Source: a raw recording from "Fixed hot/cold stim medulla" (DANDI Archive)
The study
The authors image live larval zebrafish by two-photon microscopy while the water flowing past is warmed and cooled, to ask how neurons of the medulla represent hot and cold. Optical planes were recorded one after another, each during its own run of the same temperature sequence.

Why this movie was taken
It is one plane (index 2) of that collection, from fish 62 (5 days post fertilisation, nac -/-; Elavl3-H2B:GCaMP6s), not chosen for its content and possibly uneventful. It is aimed at the medulla (hindbrain) but may include neighbouring regions. One grey panel: each small spot is a neuronal nucleus, brighter when its neuron is active. 171 frames, each a 6.3 s average (15 raw frames), 0-1068 s, so fast events are blurred; pixels 0.893 µm. Fixed contrast, light smoothing, no motion or bleaching correction; speckle is photon noise, the focal plane can drift, and orientation is uncertain. Approximate temperatures: 24.6 °C to 43 s; 20.7 at 86 s; 23.5 at 110 s; 27.6 at 171 s; 31.0 at 230 s, held to 316 s; 20.7 at 428 s; 19.3 at 506 s; 23.8 at 556 s; 29.9 at 674 s, held near 30.3 to 764 s; 25.9 at 821 s; 20.5 at 931 s; 19.5 to 986 s; 26.3 from 1021 s.

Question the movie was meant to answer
Does the brightness of any nuclei change with water temperature, and if so when and where?

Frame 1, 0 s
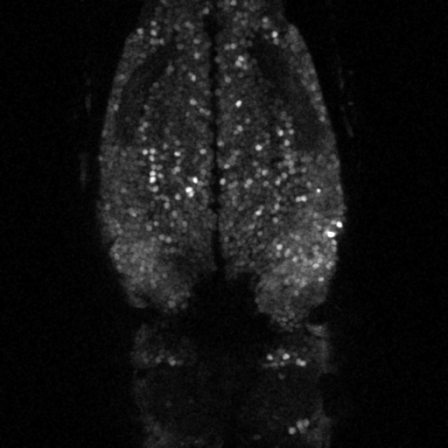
The hindbrain of a 5-day-old zebrafish larva is sampled here at single-neuron resolution. Histone-tethered GCaMP6s sits in the nuclei of most differentiated neurons and brightens when spiking raises nuclear calcium, with slow decay over seconds. The medulla forms two halves flanking a dark midline, with nucleus-poor lateral areas that are probably neuropil, where axons and dendrites meet. It narrows at one end, probably toward the spinal cord; the dense, finely packed flanks at the other may be cerebellar or rostral hindbrain, with separate, sparser tissue beyond.

In other zebrafish work, skin sensory neurons, including trigeminal ones, carry temperature into the hindbrain, where neurons respond to warming, cooling or absolute level and influence swimming. The coming cool–warm–cool–warm–cool sequence can test these alternatives, although temperature also directly alters indicator fluorescence, so uniform shifts are weak evidence for firing.

At about 24.6 °C, before the first cooling, most nuclei are dim, while scattered bright ones lie on both sides, including a lateral column, a paramedian cluster and a very bright pair at one lateral edge. These may be tonically active neurons or simply strong expressers; a single frame cannot distinguish them, nor show any thermal response yet.

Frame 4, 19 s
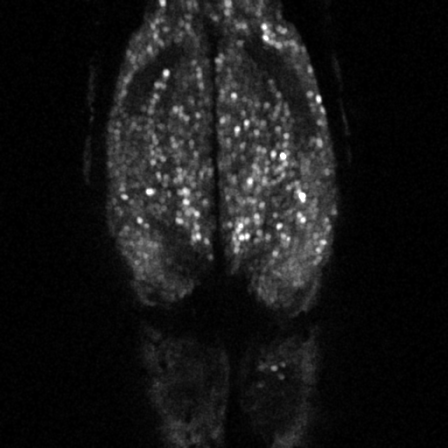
The fish is probably shifting in the focal plane during this baseline. Water is still near 24.6 °C, so none of these changes can be credited to cooling. The brain outline narrows, and the tissue beyond the dense flanks, probably midbrain, loses its bright lateral groups by 6 s and looks different again by 19 s. Different neurons are therefore entering the plane, and a nucleus that vanishes, such as the bright lateral pair, has not necessarily fallen silent.

One lateral column stays recognisable and bright from 6 to 13 s, consistent with sustained firing there. By 19 s many more medullary nuclei shine, including groups on both sides of the midline near the dense flanks. A spontaneous swim attempt could both move the brain and recruit hindbrain motor networks, but a deeper or shallower layer of brighter cells would look similar. The vertically stretched nuclei favour motion during that average, so firing remains unproven.

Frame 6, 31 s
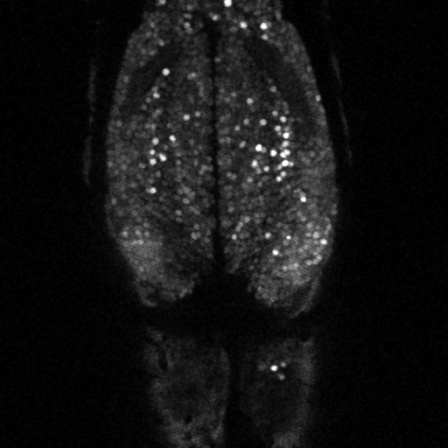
The hindbrain seems to be settling after the disturbance around 19 s, with a transient burst of activity fading while a lateral group stays active. Nuclei are now round and separate, and the same ones can be followed from 25 to 31 s, so brightness changes over this step are better evidence of firing than before. The paramedian groups near the dense flanks, bright on both sides at 19 s, are weaker at 25 s and mostly dim by 31 s. This decline fits slow clearance of nuclear calcium after a brief burst, possibly tied to a swim attempt, though a residual focus shift could contribute.

A lateral column in one half stays bright, and one neuron just medial to it brightens further. Its partner column across the midline has fewer bright nuclei, reflecting either lateralised activity, as in known hindbrain turning or gaze circuits, or a tilted plane. With water still near 24.6 °C, this is ongoing background activity against which thermal responses must be judged.

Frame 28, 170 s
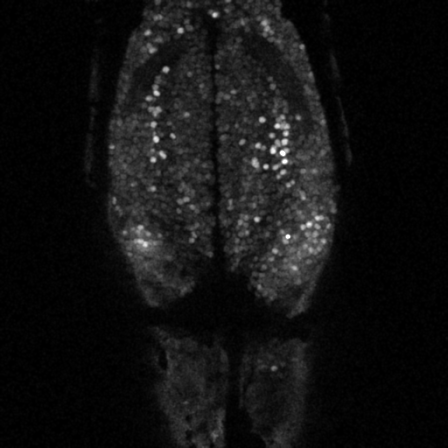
The medulla responds to the first cooling with a bilateral rise in activity that lasts as long as the water is coldest. As the water falls through about 23.4 °C at 57 s, a paramedian group near the dense flanks brightens strongly, mainly in one half; by 75 s, near 22 °C, its counterpart across the midline and many scattered medullary neurons have joined. They stay bright to 94 s, just past the 20.7 °C minimum. Silent nuclei keep the same pattern from before the cooling to 101 s, so the focal plane is steady, and neighbours stay dim, so neither drift nor a temperature effect on GCaMP6s alone can explain it. By 101-106 s most have faded, although the rewarming water is still colder than at 57 s. This suggests cold combined with falling temperature, or adaptation. Similar groups lit up at 19 s without cooling, so swim-related drive can recruit them too.

A brief bilateral brightening at 119 s coincides with a step in the focal plane and is less secure. The lateral columns peak near the cold minimum; one then stays strong through warming to 27.5 °C, while the other loses about half its signal. A small cluster in one dense flank brightens from 126 s, possibly warm-driven, but follows that plane shift.

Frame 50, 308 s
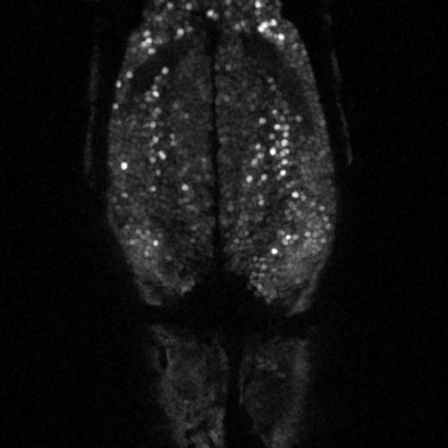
The medulla now shows its best candidate for a sustained heat response, while its medial neurons are at their quietest. Paired groups at its narrow, probably caudal end, beyond the arc-shaped lateral neuropil, stayed at baseline through the 28 °C step. They strengthen from 232 to 245 s, as the water reaches 31 °C, and stay bright to 308 s, more strongly in one half. A neuron at one lateral edge builds up over the same period, is strong by 264 s and persists, while another in a dense flank builds up during warming. The stable brain outline and dim neighbours favour firing over drift. A threshold near 30 °C and persistence on the plateau suggest coding of warmth itself, though cooling must switch these cells off to confirm it.

A paramedian chain flares at 239 s, mainly in one half, and is gone by 264 s. It is local and consists mostly of other nuclei than the paramedian cells of the first cooling, which stay largely dim, while scattered medial signal is only about a third of its first-cooling peak. A local flare like this, perhaps with a swim attempt, therefore does not undo their cold preference. The flank clusters I called possibly warm-driven fade near peak heat and partly recover by 308 s, so they do not track absolute temperature. The lateral columns remain active, one more strongly than the other.

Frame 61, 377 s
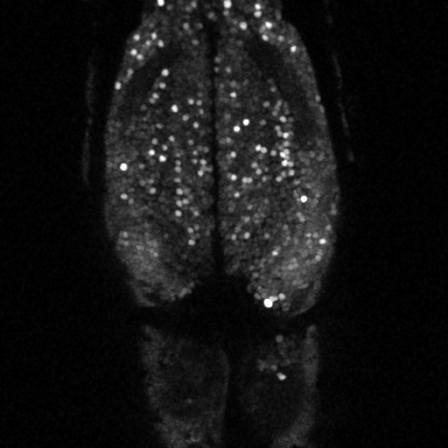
The medulla answers the second cooling with a bilateral, progressive recruitment of medial neurons. These cells are sparse at 333 s, emerge from 339 to 352 s, and spread along both halves by 377 s, more than doubling the mean medial signal. In one half the paramedian group near the dense flank peaks around 364 s and then weakens, while two neurons nearer the caudal end become bright only at 377 s, suggesting staggered activation. A build-up over 40 s is longer than the earlier flares and repeats the first cooling. Recruitment begins near 29 °C, above baseline, which favours falling temperature over absolute cold, though repeated swim attempts could also drive it.

A neuron at the tip of one flank and a few midbrain cells also brighten. The focal plane shifts during this step: the midbrain outline changes, and so does the pattern of silent nuclei across the medulla. Some newly bright cells may therefore have drifted into focus, although the lateral columns remain traceable. The caudal groups and the lateral-edge neuron stay bright near 25 °C, and those in one half even strengthen during the cooling, which weakens their claim to code warmth.

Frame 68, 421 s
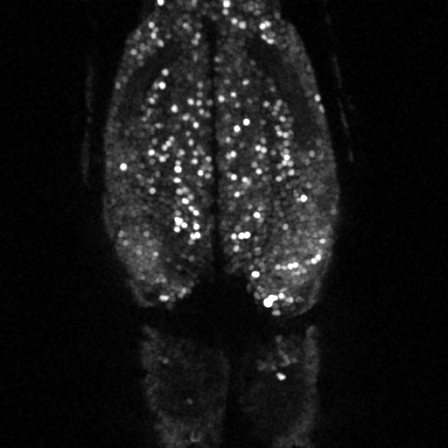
The second cooling now drives a second, stronger stage of medullary recruitment. Medial activity eases slightly until 390 s, then between 390 and 402 s, as the water falls from about 24 to 23 °C, compact paramedian groups near the dense flanks light up on both sides. They stay bright to 421 s, near 21 °C, as more neighbours join in one half. Because the outline is stable and nearby nuclei stay dim, this is probably firing. The same region brightened near 23 °C in the first cooling, so a cold threshold combined with falling temperature is plausible; holding for 20 s argues against one brief swim burst, but not repeated attempts.

One flank follows later: its tip cluster grows, and by 415 s a row of neurons fires together, possibly a cerebellar layer receiving shared input. Several of the most lateral caudal neurons dim while other caudal cells brighten, so my caudal "heat" group is mixed, and only those that dim remain warmth candidates.

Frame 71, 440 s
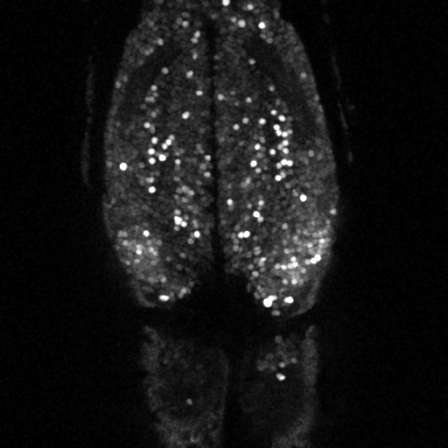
The medulla eases off its medial cooling response and strengthens a different set of neurons as the temperature ramp ends. Cooling slows sharply near 428 s, at about 20.7 °C, and scattered medial cells weaken from 427 s. By 440 s their mean signal has lost about a third, yet it is still more than twice its level on the heat plateau, and the water is no warmer. The part that is lost favours sensitivity to falling temperature, adaptation or the end of a swim bout; the part that remains fits sustained cold. Compact paramedian neurons beside the dense flanks stay at full brightness on both sides, making them the best candidates for a longer-lasting cold signal.

The lateral columns strengthen on both sides as the medial cells weaken, so calling them simply tonic was wrong. This opposite change could reflect inhibition between the groups or release from a motor state. Both dense flanks also recruit many neurons, consistent with broad cerebellar input, if these are cerebellum. The lateral caudal cells dim mainly now, well after the water left the warm range, which weakens them further as warmth detectors.

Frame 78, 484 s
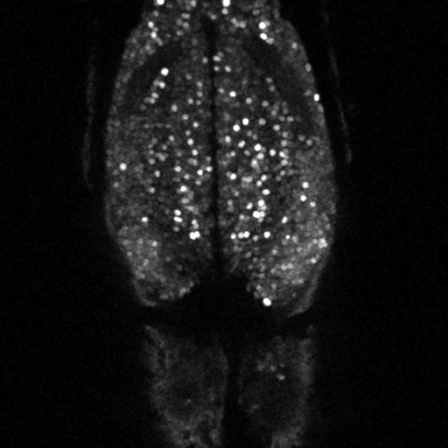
The medulla recruits its medial neurons in repeated bursts while the water cools only slowly, from about 20.5 to 19.7 °C. Scattered cells in both halves brighten from 446 s and peak at 452 s, and most are dim again by 465 s. A second wave starts around 477 s and is strong by 484 s. Such on-off activity does not follow the nearly steady temperature, so the medial fading near 430 s is weaker evidence for sensitivity to falling temperature. Cold may instead raise the drive for intermittent swim attempts, though no behaviour is recorded.

The lateral columns are bright alongside the medial cells at 452 s but dim as the second wave peaks, so simple mutual inhibition is unlikely. Caudal neurons join both bursts, which further undermines a warmth role for that group as a whole. Several compact paramedian cells stay bright throughout, making them the better candidates for sustained cold. The flank-tip clusters fade by 471 s, but the midbrain outline has also changed, so focal drift could contribute.

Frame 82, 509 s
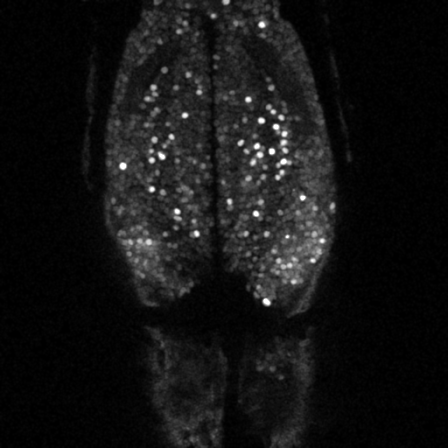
The medulla ends its second medial burst and returns to lateral-column activity while the water sits at its coldest, near 19.3 °C. Scattered medial neurons are already weaker at 490 s and mostly dim by 496 s, a pace that fits firing stopping and nuclear calcium then clearing. The lateral columns brighten over those same frames, most strongly in one half, and hold to 509 s, so they are probably still firing. This repeats the handover seen near 430 s, again with almost no temperature change and a stable outline. An internal or motor-state alternation therefore explains it better than temperature, although the two groups did overlap at 452 s.

The compact paramedian neurons do not follow this handover. The same few nuclei beside the dense flanks, bright on both sides almost continuously since 396 s, are still at full strength at 502 s. At 509 s, just as the water turns toward warming, some of them lose much of their signal while others hold. Activity that ignores the burst cycle and lasts through the cold supports a sustained cold drive. Many caudal cells fade, while both dense flanks recruit small groups, including a row in one, consistent with shared input if these are cerebellum.

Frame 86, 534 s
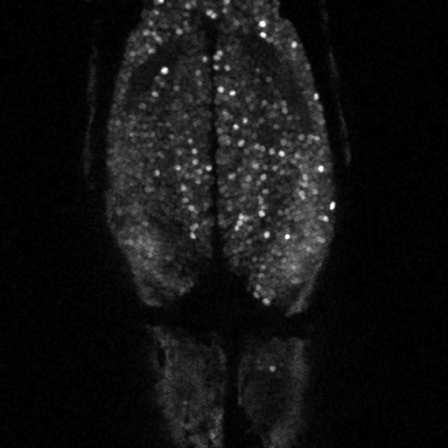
The medulla loses its sustained cold signal and then switches state as rewarming begins. The compact paramedian neurons beside the dense flanks, bright almost continuously since 396 s, are all much dimmer by 515 s and mostly silent by 521 s, with the water only at 20-20.7 °C. They were recruited near 23.6 °C while cooling, so they fire in colder water mainly while it is not warming, as in the first cold cycle; adaptation is less likely, because the drop comes at the turn. One neuron at a lateral edge does the opposite, igniting at 509-515 s and staying bright.

The lateral columns stay bright to 521 s, lose much of their signal by 528 s and are largely dim by 534 s, a pace that fits calcium clearing after firing ends. Scattered medial neurons emerge in both halves, including a small paramedian chain, as the water warms from about 20.5 to 22 °C, more weakly than in the cold bursts. Earlier handovers came at nearly steady temperature, so this one may be a swim-related or internal switch. Caudal neurons brighten on both sides from 528 s, as do lateral cells in one half only. Both dense flanks quieten, one after peaking near 515 s. The midbrain outline changes by 528 s, so some of this may be drift.

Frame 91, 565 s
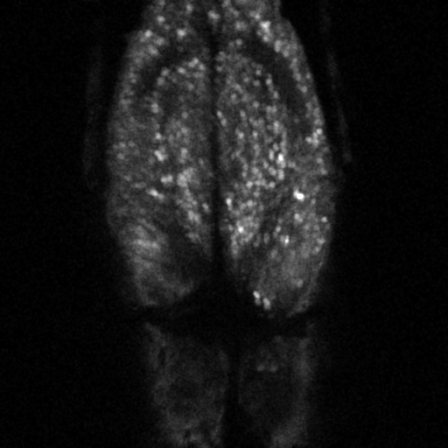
The medulla drops its medial burst almost at once, then a large bilateral event breaks out. Medial neurons active at 534 s are mostly dim by 540 s although warming continues steadily, so I correct my suggestion that thermal change itself drives them: a brief internal or motor-related burst fits better. The lateral columns return by 540 s and stay strong on both sides to 559 s, the same alternation seen in the cold. In one flank, a lateral cluster peaks near 547 s and fades, while a pair at its medial tip stays bright, so flank neurons do not act as one unit.

At 565 s, near 24.5 °C, medial, paramedian and caudal-lateral regions brighten together. Nuclei are stretched lengthwise, as at 19 s, so the fish probably moved, perhaps in a vigorous swim attempt that recruited motor networks. Smearing alone should not add this much signal, but a shift into a brighter layer could. Decay in the same nuclei after refocusing would support firing.

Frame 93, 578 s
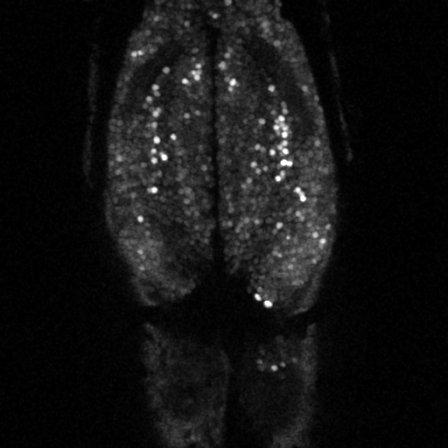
The medulla was indeed firing broadly in the event at 565 s, and most of that activity now shuts down within one or two averages. At 572 s the nuclei are round and separate again, yet medial, paramedian and caudal-lateral neurons are still bright on both sides. By 578 s most of them are dim while the outline holds. This is the decay I asked for, and it fits a short burst followed by nuclear calcium clearing. With the motion, it makes a vigorous swim attempt the likeliest cause, though a small residual focus shift cannot be excluded.

The lateral columns stay bright on both sides throughout, so they were co-active with the medial burst and do not simply alternate with it. Small groups beside the midline at the caudal end and the pair at one flank tip also persist. Since the water keeps warming, to about 25 °C, the fading caudal-lateral cells are poor warming detectors; the persistent cells need the coming plateau to test them.

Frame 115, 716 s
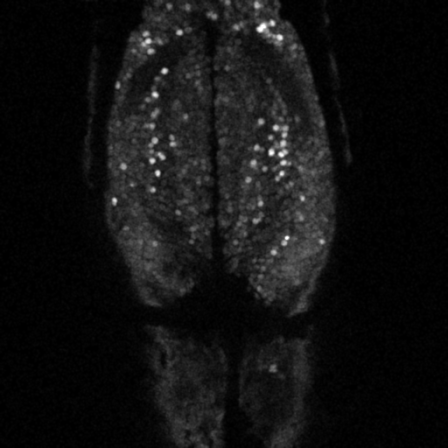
The medulla recruits its caudal-lateral neurons again as the second heat plateau begins, which revives them as warmth candidates. Paired groups beyond the arc-shaped neuropil are modest at 672 s, near 29.9 °C, stronger by 691 s and clearly bright on both sides by 716 s. The same region strengthened in the first heat, so I discounted it too far after its cold bursts; it may mix heat-driven and motor-related cells. The slow, local build-up with a steady medullary outline favours firing. A lateral-edge neuron also becomes bright.

Warming is punctuated by another medial burst at 622 s, near 27 °C, gone by 647 s. The lateral columns are much dimmer during it and return afterwards, so this looks like another state switch, although slightly stretched nuclei allow some motion. A small paramedian group near one dense flank outlasts the burst to 691 s, then fades on the plateau, perhaps preferring rising temperature. The caudal midline cells are lost by 603 s and the flank-tip pair fades, so neither tracks warmth.

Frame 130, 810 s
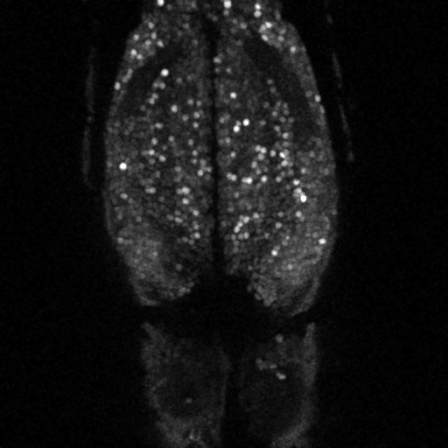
The medulla repeats its cooling recruitment, after small paramedian flares that need no temperature change. On the steady 30 °C plateau, paramedian spots near the dense flanks brighten on both sides at 729 s, dim by 735 s and brighten again at 748 s. These flares are brief, less than half as strong as in the cold, and come mostly from other nuclei; most of the paramedian cells that stayed bright through the second cold remain dim. They fit state or motor drive and do not remove the cold preference of those cells. By 792 s, near 28 °C, paramedian neurons fire alongside bright lateral columns. By 810 s, near 27 °C, scattered medial cells join in both halves as the columns weaken, and several of the cold-period paramedian cells start to reappear. A similar start near 29 °C in the second cooling makes falling temperature a plausible trigger.

One lateral neuron brightens around 760-766 s and stays bright, making it a cooling candidate, although the focal plane is shifting. Its counterpart in the other half was already bright by 722 s in steady heat, as in the first heat, so it is not one. A flank-tip cluster flares at 779 s and is gone by 792 s. The caudal-lateral groups remain active despite cooling, and the newly bright lateral-edge neuron was lost by 729 s in full heat, so its warmth role fails.

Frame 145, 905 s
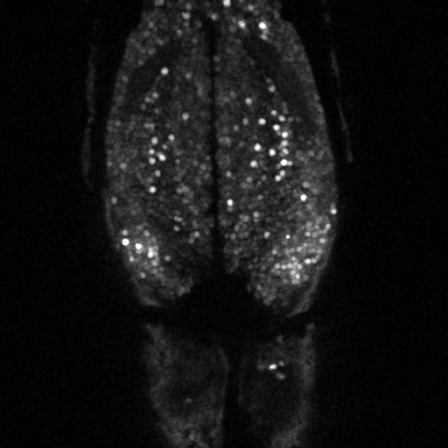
The medulla switches its paramedian neurons on and off during a cooling that comes in two steps: fast to 25.9 °C at 821 s, a slow drift to 24.5 °C at 879 s, then fast again to about 22.5 °C. The scattered medial cells are mostly dim by 829 s. The paramedian groups return at 842-854 s during the drift and fade by 873 s. A stronger flare starts at 885 s, one average after fast cooling resumes. It stays bright in most of the same paramedian nuclei to 898 s, and has lost about half its signal by 905 s. Internal or motor state must set some of this timing, but the link between renewed cooling and the strongest flare, in nuclei also bright in both earlier colds, favours a cooling drive as well.

One neuron beside the midline is brightest at 866-879 and 898-905 s and weaker during the flare, suggesting an opposed state, although it fired together with the paramedian groups in the first cooling. The dense flanks follow the quiet phases: one lights up at 873 s, and both strongly at 905 s, near 22.5 °C, much as in the second cooling.

The caudal-lateral groups fade from 829 s, and most are dim by 873 s, with neighbours in steady focus. This strengthens some of them as warmth candidates. The lateral neuron that lit in heat fades too, while the one that lit near the start of cooling stays bright.

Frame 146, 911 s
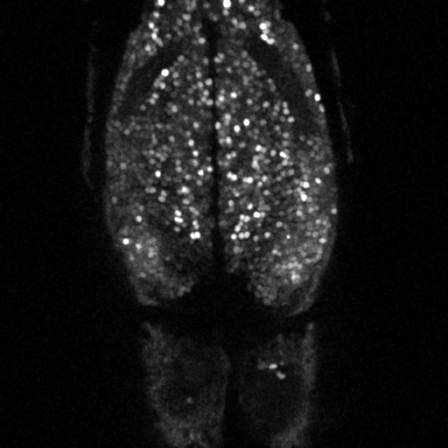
The medulla switches state within a single average: a broad bilateral burst recruits medial, paramedian and caudal neurons just as most of the lateral-column cells fall quiet. Many cells that were dim at 905 s are bright at 911 s on both sides of the midline, including compact paramedian clusters beside the dense flanks. Nuclei stay round and the medullary and midbrain outlines hold, so this is firing rather than a new focal plane. The water cooled by only about 0.5 °C, to roughly 22 °C, so temperature can hardly set so abrupt an onset. A shared motor or arousal drive, probably a swim attempt, fits better, although cold may make such bursts more likely.

The dense flanks weaken, again opposing the burst, and the near-midline neuron that was bright in the quiet phases dims too. Caudal-lateral neurons rejoin on both sides in cold water, so my renewed case for that group as warmth-coding must be limited to any cells that stay dim here.

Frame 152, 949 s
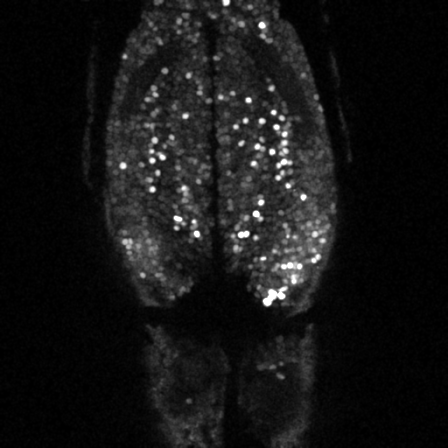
The medulla runs through two cycles of the same state switch while the water cools only from about 21.5 to 20.2 °C. The burst at 911 s is waning by 917 s and mostly gone by 924 s, as the lateral columns brighten on both sides. Medial and caudal neurons fire again at 936 s while the columns weaken, then fade by 949 s as the columns recover. Nuclei are slightly stretched at 930 s, just before this second burst, so a swim attempt probably accompanies it. Caudal-lateral cells rise and fall with both bursts, which fits motor or arousal drive better than warmth.

Several compact paramedian neurons near the dense flanks stay at full brightness throughout, as the same nuclei did in the second cold. They are not simply burst cells; cold probably sustains them, with only a lapse at 905 s.

One flank tip ignites progressively from 936 s into a very bright cluster by 949 s, with a row of neighbours active. The same tip grew in the second cooling, but it brightened there while the water was still above 25 °C, so it has no fixed cold threshold. The flare at 779 s in warm water was in the opposite tip and does not count against it.

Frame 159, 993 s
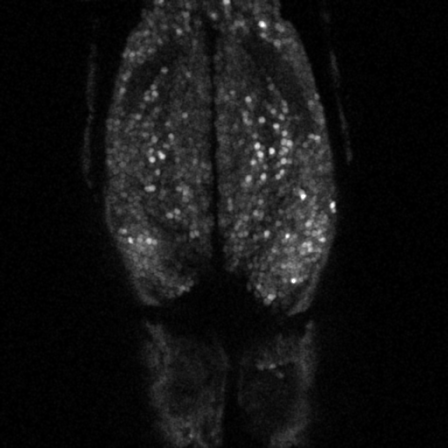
The medulla completes one more state switch, then its longest-lasting cold-period activity collapses at the turn to warming. The lateral columns are strong to 955 s. At 967 s medial and caudal neurons burst on both sides while the columns weaken, and by 980 s the columns are back, all near 19.5 °C, so internal or motor drive again explains this cycle best.

The compact paramedian neurons stay at full brightness through that burst and at 980 s. Some dim at 986 s, just as rewarming is due to begin, and all are faint by 993 s, with the water still near 21 °C. Their losses in the first two colds also came within about 15 s of the turn to warming, and in water colder than that in which they had switched on. Three repeats make loss of a cold drive that depends on the direction of change the best explanation. Adaptation alone would not keep falling at the turn, although smeared nuclei and weaker columns at 993 s suggest movement contributes to the last step.

The flank-tip cluster already fades by 980 s, before rewarming, so it does not hold a steady cold signal. One lateral neuron fades by 961 s in the cold, whereas one in the opposite half persists. The lateral-edge neuron that fired at 515-546 s ignites again by 961 s and stays bright.

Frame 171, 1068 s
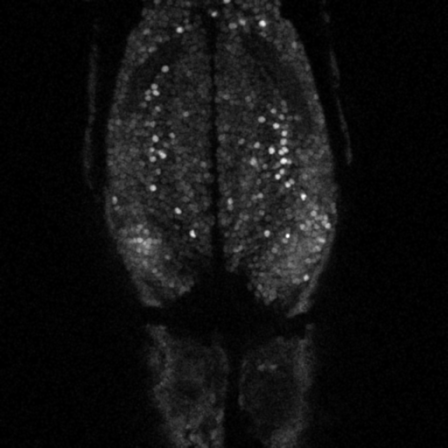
The medulla fires a weaker bilateral burst during rapid rewarming, then settles into a long lateral-column state. At 1005 s, near 23 °C, scattered medial cells and caudal-lateral groups shine while most column cells are dim, and one compact paramedian cluster is especially bright. That cluster is made of other nuclei than the cells that lasted through the cold, which stay mostly dim, so it does not contradict a loss of cold drive in them. The focal plane has also changed since 980 s.

By 1018 s the burst is largely gone, and a row in one dense flank peaks as the columns return. A short event at 1024 s, with stretched nuclei and some paramedian and caudal brightening, suggests another swim attempt at about 26 °C. The columns are strongest at 1030 s and stay active to 1068 s on nearly steady water near 26.3 °C, with no later broad burst. Strong bursts recurred at shorter intervals in the cold, so cold or changing temperature probably raises the drive for them, though internal state could vary by itself.

The lateral-edge neuron is mostly lost by 1018 s. It also lit late in the second cold and outlasted the start of rewarming, so its response repeats and it is a good candidate for delayed cold coding. A neuron near the midline brightens at 1061-1068 s, but it has flickered on and off at many temperatures.

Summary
The larval medulla carries ongoing activity on which cold imposes a clear bias. H2B-GCaMP6s reports it as nuclear calcium that outlasts firing by seconds. Paired lateral columns are active for long periods, while scattered medial and paramedian neurons fire in bilateral bursts. Medial activity rose in all three coolings (57-94, 339-509 and 885-986 s) and lay two to four times lower on both heat plateaus. Compact paramedian neurons beside the dense flanks stayed bright almost continuously through the cold (396-502 and 911-980 s) and shut off within about 15 s of each turn to warming. Near 19-22 °C, bursts and column activity also alternated at nearly steady temperature (446-509 and 911-980 s). Some bursts coincided with movement (19, 565 s), so swim drive is likely, though behaviour was not recorded. Caudal-lateral neurons strengthened on both heat plateaus (232-308 and 691-716 s) but stayed bright into cooling and joined cold bursts. After rewarming the columns dominated to 1068 s.

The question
Yes, mainly for cold. About 105 of 540 nuclei fell as temperature rose (correlation below -0.5), against about 7 expected by chance; 33 rose with it, against about 9. Four well-tracked paramedian nuclei, two on each side, averaged above a fixed bright level in nearly all frames below 20.5 °C and none above 29 °C. They switched on near 23-24 °C while cooling and off at 20-22.5 °C while warming, so direction matters as well as level. They can also fire briefly near 25 °C, at 19, 622 and 848 s. Flares in steady heat (729 and 748 s) were weaker and came mostly from other nuclei. For warmth, caudal-lateral groups rise only near 30-31 °C, but cold bursts (911 s) also recruit them. The focal plane shifts with thermal history, resembling itself at 377 and 810 s and differing at 1068 s, so individual cells need care. The first cooling has no such shift, and three other planes of this fish show a similar cold-preferring group. Whether the drive is thermosensory or works through swimming is not resolved.

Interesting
1. The lateral columns often weaken as medial neurons burst (484, 528-540, 622, 911, 936 and 967 s), though both were active at 452 and 572 s. This could be a switch between motor or arousal states. Bursting increases in the cold, whereas in another hindbrain circuit, which controls turning, warming speeds left-right switching (PMC10171858), so simple temperature-dependent kinetics seem unlikely here. I am fairly sure of the pattern and unsure of the cause. Faster imaging with tail and eye recording, then silencing one group, would test it.

2. One lateral neuron lights up on both heat plateaus (by 264 and 722 s), stays bright into cooling at 377 and 810 s, and is dark at 1068 s at a similar temperature. An edge neuron does the reverse, igniting late in both long colds (515 and 961 s) and outlasting the turn to warming. Such cells could encode thermal history. The focus shift lowers my confidence, most for the first. Volumetric imaging, with matched temperatures reached from above and below, would separate these.

3. Small clusters in the dense flanks ignite separately: one tip at 377-440 and 942-980 s, in cooling or cold water, and the opposite tip only briefly at 779 s. If cerebellar, they could receive local sensory or motor input. I am moderately sure of the clusters but not of their identity. Cell-type markers and behavioural recording would help.

